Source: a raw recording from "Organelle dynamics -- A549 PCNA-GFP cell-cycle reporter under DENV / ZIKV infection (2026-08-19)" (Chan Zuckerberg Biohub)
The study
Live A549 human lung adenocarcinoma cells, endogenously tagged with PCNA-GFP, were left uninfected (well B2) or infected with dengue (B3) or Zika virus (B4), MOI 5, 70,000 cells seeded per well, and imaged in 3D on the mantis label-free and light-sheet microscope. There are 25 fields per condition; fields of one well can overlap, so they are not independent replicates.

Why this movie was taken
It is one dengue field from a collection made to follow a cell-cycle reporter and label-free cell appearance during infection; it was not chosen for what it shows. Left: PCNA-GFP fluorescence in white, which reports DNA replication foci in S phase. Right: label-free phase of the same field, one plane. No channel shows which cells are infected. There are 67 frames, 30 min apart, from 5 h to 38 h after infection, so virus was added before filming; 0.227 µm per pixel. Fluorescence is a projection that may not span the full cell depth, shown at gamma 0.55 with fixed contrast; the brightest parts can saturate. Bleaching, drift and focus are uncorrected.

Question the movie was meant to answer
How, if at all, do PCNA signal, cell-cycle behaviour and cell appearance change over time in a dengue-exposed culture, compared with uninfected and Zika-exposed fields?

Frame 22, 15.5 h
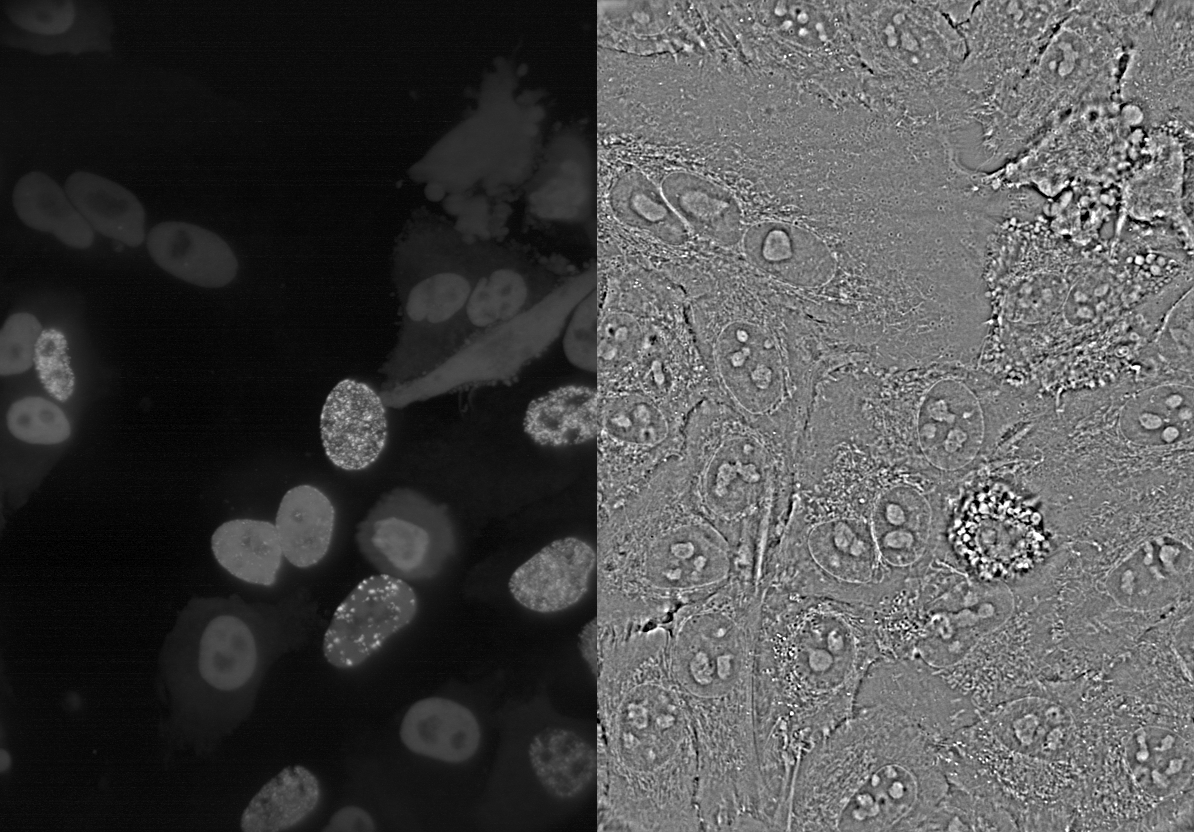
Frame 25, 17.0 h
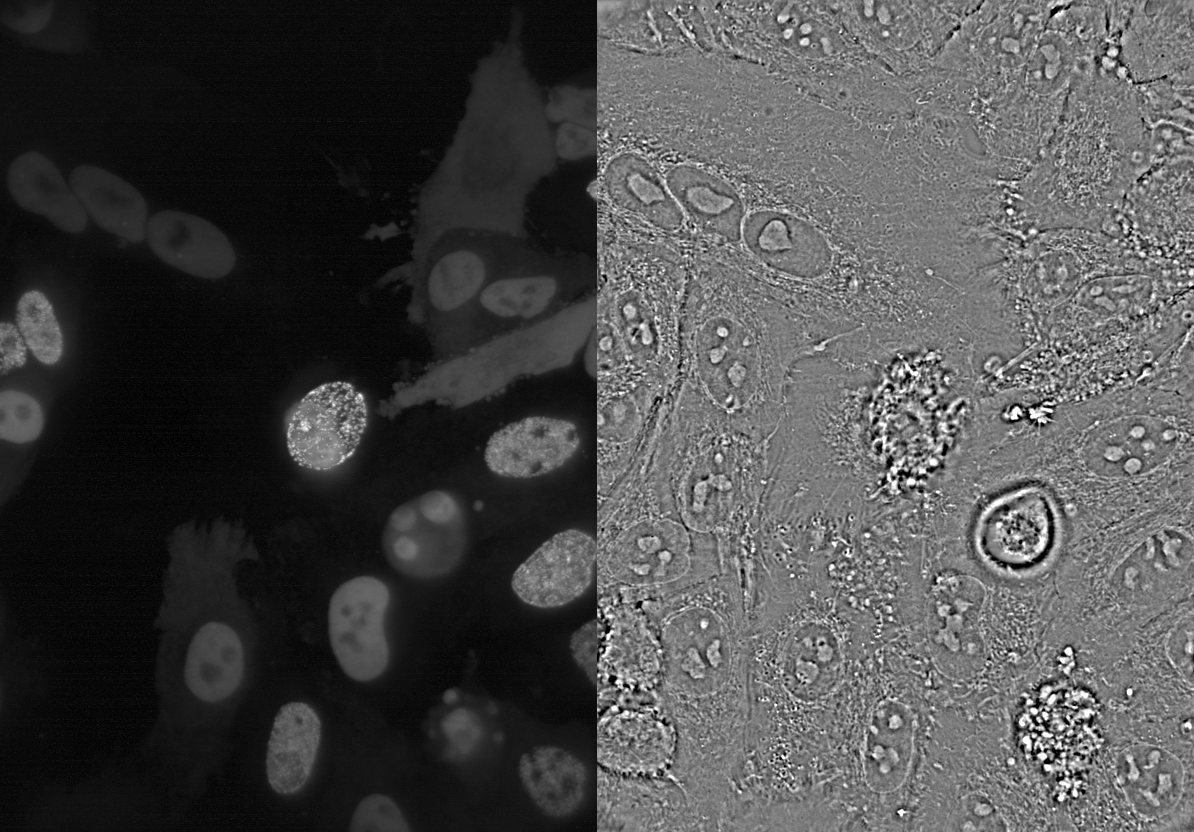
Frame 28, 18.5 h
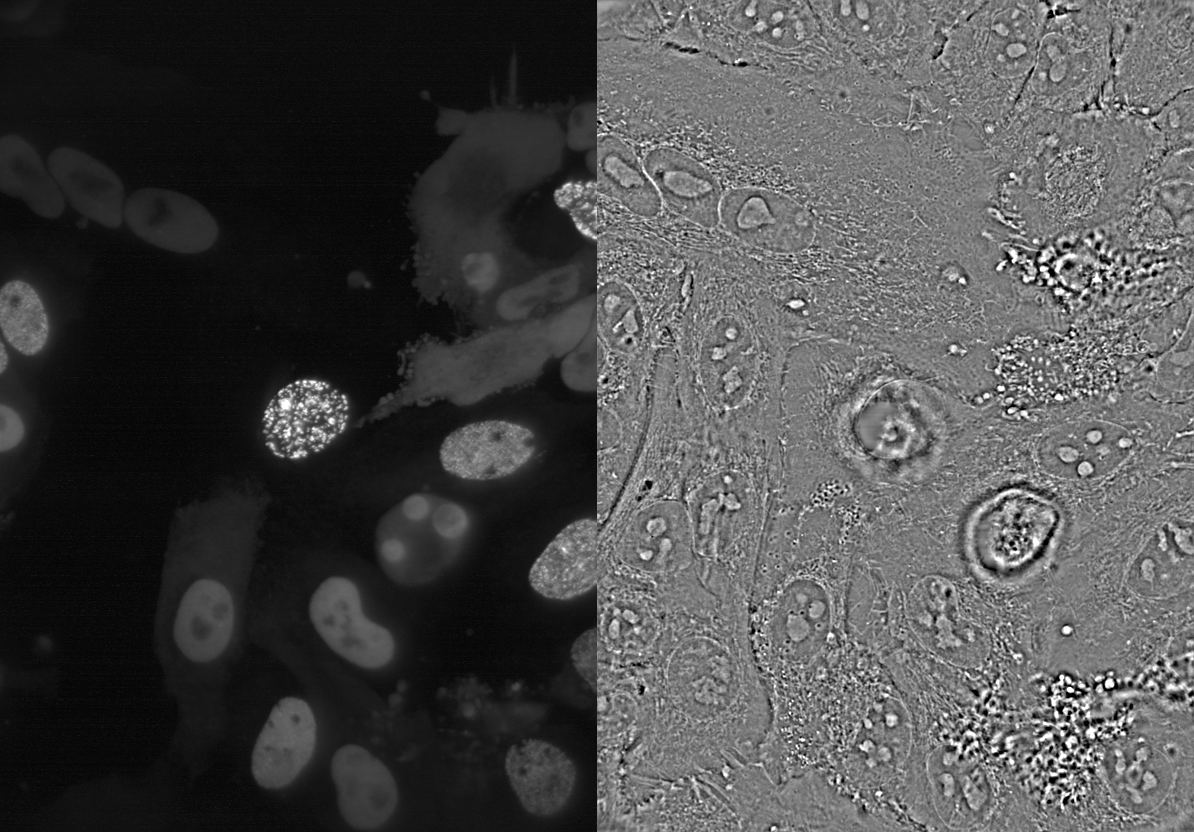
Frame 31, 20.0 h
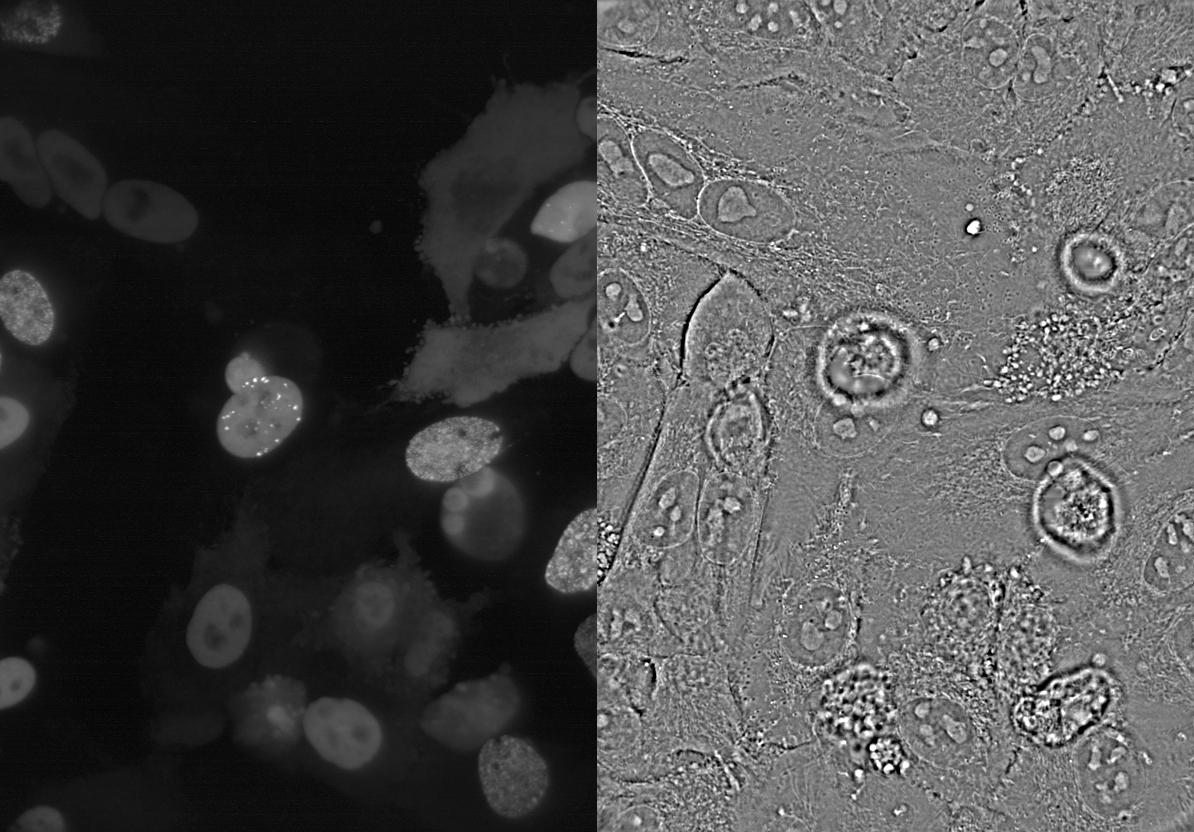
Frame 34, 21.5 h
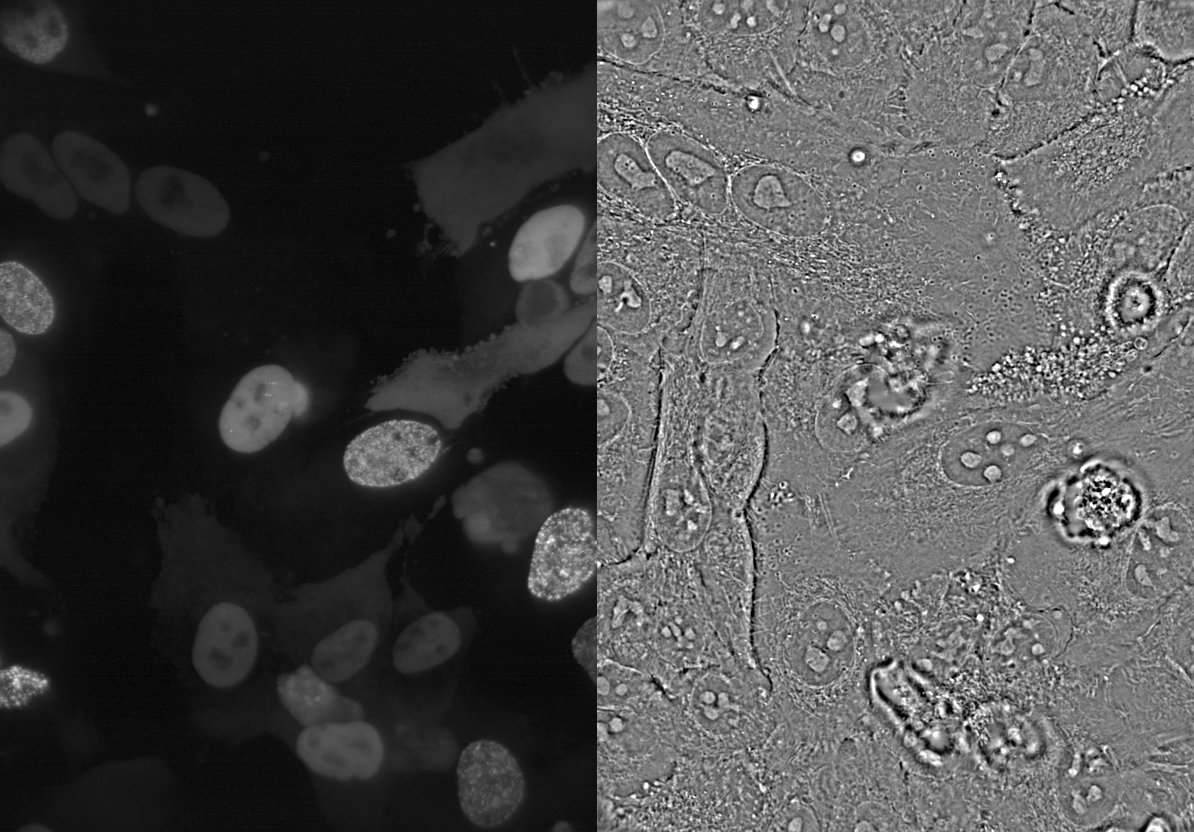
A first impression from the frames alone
Death falls mainly on PCNA-bright cells, while low-PCNA neighbours survive and divide. Seen: most corpses that can be traced come from cells with clear PCNA signal, including the multinucleate and sheet-like cells. Many flat low-PCNA cells lie among them and stay intact, with several dividing at 35-38 h. One late corpse over low-PCNA cells has little fluorescence. Inference: susceptibility may differ by reporter level, clone, proliferative state or light absorption through GFP, possibly interacting with virus, since uninfected comparison fields show little debris. This could bias the whole assay. Tracing is easier in bright cells, so part of the contrast may be detection bias.

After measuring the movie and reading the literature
Untagged cells keep dividing as tagged ones die
The dengue-exposed cultures hold cells that carry the glowing PCNA tag and cells that do not; in three fields 22 of 25 traceable deaths were in tagged cells and 15 of 18 divisions in untagged ones, but tagged cells also started as the majority, so a higher risk of death per cell is likely rather than proven.

What could not be shown comes first. A higher risk of death per tagged cell needs complete single-cell tracks or a blind phase-only trace. I have neither, and against the starting composition, 43 of 57 intact nuclei tagged in two dengue fields, the tagged share of deaths is not a significant excess (22/25, p=0.10; automatic 43/56, p=0.48). Against the mid-film composition of the main field it is (16/19, p=0.009).

What is seen is a mixed culture. Nuclei chosen in phase fall into dark and tagged groups already at 5 h. Dark cells are not resting: six divided in the main field after frame 20, and one was followed in sampled frames for about 11 h into mitosis and two daughters without PCNA signal. As PCNA is needed for replication, these cells most likely lack a working tag. 'Low PCNA' should read 'reporter-null'.

In the three dengue fields, phase-detected events that I classified by eye gave 22 tagged and 3 dark deaths, and 3 tagged and 15 dark divisions. An automatic check, comparing long-lasting with brief debris, points the same way (43:13 versus 19:23, p=0.0016), but only the main field is significant alone, and Zika is not. Tagged nuclei fell from 16 to 9 and from 27 to 10 in the two dengue fields counted; in the uninfected field counted they rose from 12 to 15. The dark share rose there too, so outgrowth contributes. Dark cells are not immune: clear dark deaths occur under dengue and Zika.

GFP enrichment in textured debris is no evidence, because uninfected fields show it equally. Projection can lay a corpse over another cell. Each condition is one well, the reader saw GFP, and p values are optimistic.

Of the first reader's causes, quiescence is contradicted by dark divisions, and light through GFP alone is unlikely because tagged cells in two uninfected fields survive and divide. Light with virus, lineage, infectability and antiviral response are untested. I favour a lineage difference at about even odds.

There is no source paper. The nearest opened work shows stable clonal differences in adenovirus susceptibility in A549 (PMC11542551); another shows clonal effects of editing on pestivirus infection (PMC8704300). New here is only the live side-by-side contrast under dengue in these three fields. Practical message: the PCNA read-out misses a dividing part of this culture, about a quarter of nuclei at the start of two dengue fields and half to two thirds at the end.

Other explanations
A. Composition and detection: most deaths are GFP+ largely because GFP+ cells were the majority and their corpses are easier to trace: about 35%. Supported by a check. Against: the share of GFP+ nuclei falls to about a third to a half by frame 67, and the phase detector readily found dark mitoses.
B. Proliferative state (dark = quiescent): about 3%; contradicted by 15 dark mitoses.
C. GFP light damage alone: about 5%; GFP+ cells in two uninfected fields mostly survive and divide. Light plus virus: about 10%, untested (no phase-only arm).
D. Virus switches the reporter off so survivors look dark: about 5%. Dark nuclei exist at 5 h, and the followed dark lineage stays dark; a contribution in untracked cells is not excluded (three intermediate nuclei at frame 67).
E. Dark cells immune: rejected. Clear dark deaths in main (frame 56), B3_0128 (frames 22, 49) and Zika (frames 57-63).
F. Shape or crowding: GFP+ cells are more compact and granular even without virus; about 15%, may overlap with lineage.
G. Outgrowth or migration of dark cells: likely contributes to the rising dark share, which also rises in the uninfected field.

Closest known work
Nearest, passages opened: PMC11542551. Clonal A549 populations differ in adenovirus susceptibility with memory of weeks. Same: A549, pre-existing differences in infection outcome. Differs: DNA virus, infection index, separate clones. Left as new: a live side-by-side contrast of reporter-positive and reporter-null A549 under dengue, with the death excess unproven.
PMC8704300 (passages opened): CRISPR knock-out MDBK clones vary in pestivirus susceptibility; warns of clonal selection. Differs: receptor knock-out, bovine, no live death.
PMC9640912 (passages opened): live DENV reporter in U2OS, signal from about 8 h; no tagged-versus-untagged comparison in passages read.
Abstract only: PMC9682998 (interferon bystander protection in A549, other viruses), PMC3966871 (DENV-2 A549 proteomics), PMC8718804 (blue-light phototoxicity).

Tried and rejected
Loose roughness threshold: marked normal cytoplasm as debris; discarded. GFP share of stricter debris: equally high uninfected; not used. Mean pre-event GFP over all detector hits equals coverage (0.44 vs 0.40 main; 0.45 vs 0.49 in B3_0128; 0.50 vs 0.46 in B3_0041; 0.43 vs 0.39 Zika): no excess, though hits mix mitoses, ruffles and drift. Rectangular dark-zone foci test: contaminated by passing GFP+ nuclei; discarded. Per-cell track sheet: images not displayable. Automatic duration check crashed at the last uninfected field (B2_0135); B2_0053 gave 2:0 lasting, 3:3 short (p=0.46).
Image artefacts: no repeated frames, negligible saturation, no frame-1 overlap among the three dengue fields with a positive control. The projection may miss thin or deep signal, but a nucleus about 30-fold dimmer (illustrative values) beside in-focus bright nuclei is unlikely to be a projection effect. Projection can lay a floating corpse over a GFP+ cell and so mislabel it; phase is a single plane, so corpses above it can be missed. Bleaching cannot create dark nuclei at frame 1.

